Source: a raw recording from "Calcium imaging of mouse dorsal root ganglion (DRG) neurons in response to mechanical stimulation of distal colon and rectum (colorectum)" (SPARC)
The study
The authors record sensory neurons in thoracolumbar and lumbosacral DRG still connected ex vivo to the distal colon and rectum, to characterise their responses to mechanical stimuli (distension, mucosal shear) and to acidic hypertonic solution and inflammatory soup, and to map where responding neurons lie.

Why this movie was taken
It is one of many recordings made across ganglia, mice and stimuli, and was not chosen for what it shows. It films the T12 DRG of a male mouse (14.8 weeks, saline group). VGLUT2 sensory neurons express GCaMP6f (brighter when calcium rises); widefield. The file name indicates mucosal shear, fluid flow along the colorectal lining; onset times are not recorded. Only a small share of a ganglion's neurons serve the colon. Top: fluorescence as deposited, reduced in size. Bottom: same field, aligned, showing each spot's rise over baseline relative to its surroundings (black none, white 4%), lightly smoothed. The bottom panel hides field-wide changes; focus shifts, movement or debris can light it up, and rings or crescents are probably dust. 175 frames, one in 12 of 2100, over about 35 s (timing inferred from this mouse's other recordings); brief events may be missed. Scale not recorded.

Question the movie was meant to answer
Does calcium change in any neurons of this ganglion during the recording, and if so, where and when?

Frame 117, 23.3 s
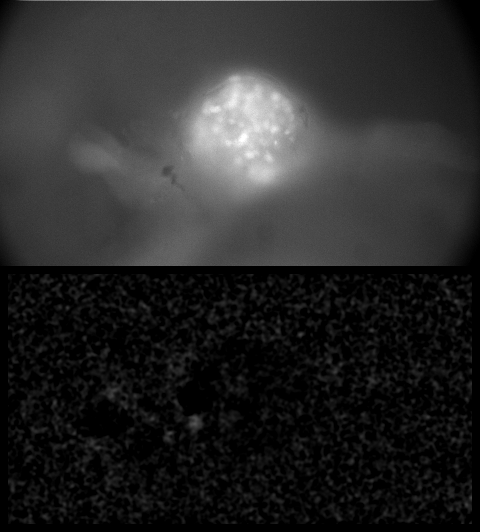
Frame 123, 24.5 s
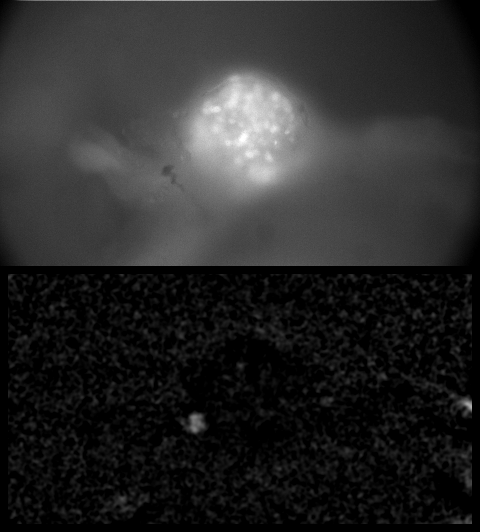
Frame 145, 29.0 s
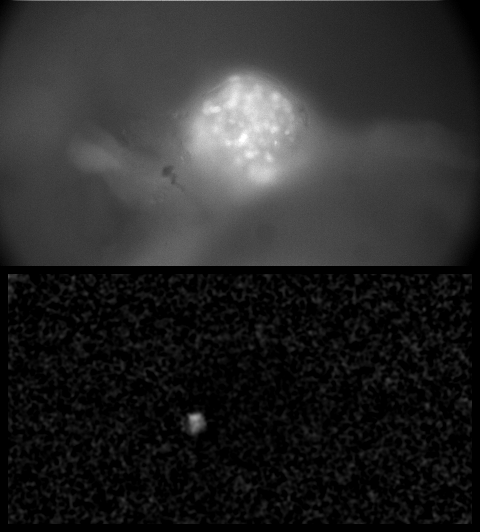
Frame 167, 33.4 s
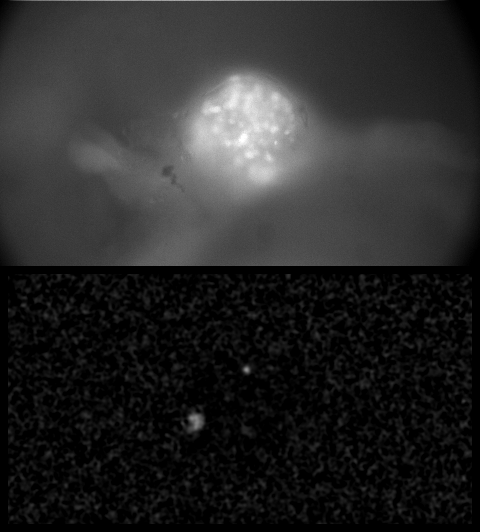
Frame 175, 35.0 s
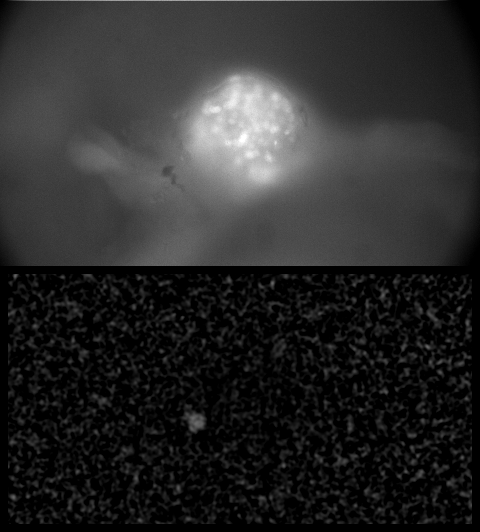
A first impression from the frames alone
A larger flank site rises over about 2 s, then stays up for more than ten seconds while the other active cells recover within a few. Seen: a compact filled patch appears at 22.7 to 22.9 s, reaches 2 to 2.5% by 24.5 s and nearly 3% from about 26 s. It stays in place after the trunk stops swinging at about 27 s and is about a fifth lower at the end. Established: a lasting GCaMP rise needs continued calcium entry or impaired clearance. Inference: this could be a slowly adapting or tonically firing neuron, or a damaged or mechanically disturbed soma losing calcium control. It is the largest and longest signal in the movie. It began during local tissue movement and no sharp soma underlies it, so a settled fluorescent particle remains a real alternative.

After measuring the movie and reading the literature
One blurred ganglion spot brightens and stays bright
In one of six films of mouse sensory ganglia, a single out-of-focus spot brightened by about 3% over two seconds and was still bright when the film ended about 11 seconds later, most likely a lasting calcium rise in one or a few nerve cells, but it began just as the tissue shifted and its cause was not tested.

Sensory ganglia in this preparation usually show brief flickers of calcium in a few cell bodies. Here two small cells do that. One site, in one of the six films I opened, behaves differently. On the lower flank, a blurred patch starts to brighten at about 22.5 s, is half way at 23.6 s, approaches 3% by 26 s and has lost about a fifth when the film stops at 35 s. It is present in the deposited fluorescence, and no other part of the ganglion changes by more than 0.43% over the same interval. So the observation stands, though it is the broadest and longest signal rather than clearly the tallest.

What cannot be tested here limits the reading. There is no calcium-insensitive channel, blocker, stimulus clock or later recording, and only every twelfth frame was kept. Calcium, the neuronal source and the trigger are therefore inferred.

The main worry is movement, because the patch begins as the ganglion dims and loses sharpness at the end of about 20 s of jitter. The tests that could be run mostly speak against it. Tissue texture at the patch is back within 0.08 px, where about 1 px would be needed. The pattern of the dip, used as a template for defocus, predicts a small fall at the patch, not a 2.4% rise. Some results speak the other way: new fine contrast appears, the ganglion stays slightly brighter than its earlier trend predicts, and in two of the five other films movement makes focal steps of about 2% that last over ten seconds. Those steps follow ganglion brightness and this one does not, but they show that a settled optical change is a serious rival, at about 20%.

I put a lasting calcium rise in one or a few out-of-focus neurons at about 70%. Single spikes in this preparation last about 1.3 s, so, if it is calcium, firing, entry or slow clearance must have continued. Nothing here chooses between a tonic cell, a spontaneous burst and a disturbed or damaged one, and no link to gut shear is shown.

It was not matched in the other five films, including one of the same field, while a planted patch of this size was recovered at 9 of 9 places. The source paper does not describe it in the parts read, and its filter would tend to remove it. Plateau-like and held-up calcium in DRG neurons with long or ongoing firing is known. What remains is one unexplained example, worth a look at full frame rate and otherwise of modest interest.

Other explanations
(a) Optical change, a fold or membrane settling in a new place or a small lasting focus change, ~20%. For: onset in the dip, edge position, new fine contrast, ganglion-wide offset afterwards, movement steps of ~2% in 2 of 5 other movies. Against: local shift <=0.08 px, defocus template has the wrong sign, nothing similar among 20,822 other ganglion pixels (max 0.43%), slow decline. (b) Settled or defocused fluorescent particle, ~6%. For: arrives with movement. Against: grows in place, none seen travelling, no sharp new object. (c) Registration or display artefact, ~2%: against, it is in the unaligned raw panel. (d) Non-neuronal calcium, ~2%: expression is VGLUT2-driven. Within the calcium reading, two other cells also fire outside the 6-26 s jitter, so stimulus-independent activity exists here; that favours no particular cause for the patch.

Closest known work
Nearest: PMC6709205 (opened by passages): in DRG neurons, trains of >50 spikes give GCaMP6s transients with a plateau in the decay; same kind of signal, but large proprioceptors and electrical stimulation. PMC11017743 (opened by passages): spontaneous firing in DRG neurons keeps calcium above the true baseline, shown with lidocaine; different ganglion, inflamed paw. PMC7991386 (opened): same preparation and indicator; single-spike transients of 1.31 s and raised baseline above 0.5 Hz stimulation; no lasting plateau in the parts read. PMC6513768 (opened by passages): lumbosacral version; none found. What is left as new: only a single unexplained example in a T12 ganglion. PMC5106201, PMC3791392 and PMC10790314 were search hits only.

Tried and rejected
Lateral shift: <=0.08 px locally against ~1 px needed. Defocus template: wrong sign. Ring normalisation: sectors do not rise. Duplicated or spliced frames: frame differences steady. Two separate cells: lobes rise together, not separable. Spike ripples: plateau SD 0.17% against 0.15% baseline, a weak negative at 5 frames/s. Positive controls: early and mid cells recovered, planted patches recovered. My first automated search missed weak sites and flagged movement edges, so it was replaced by a check. Raw-data handling: the frames are spatially reduced and 1 in 12, not time-averaged in the top panel; subsampling could alias spikes but is very unlikely to create an 11 s one-sided step; spatial reduction may blur two cells into one patch; the bottom panel's smoothing and background subtraction are not needed to see it. The film ends at 35 s, so duration is only a lower limit.

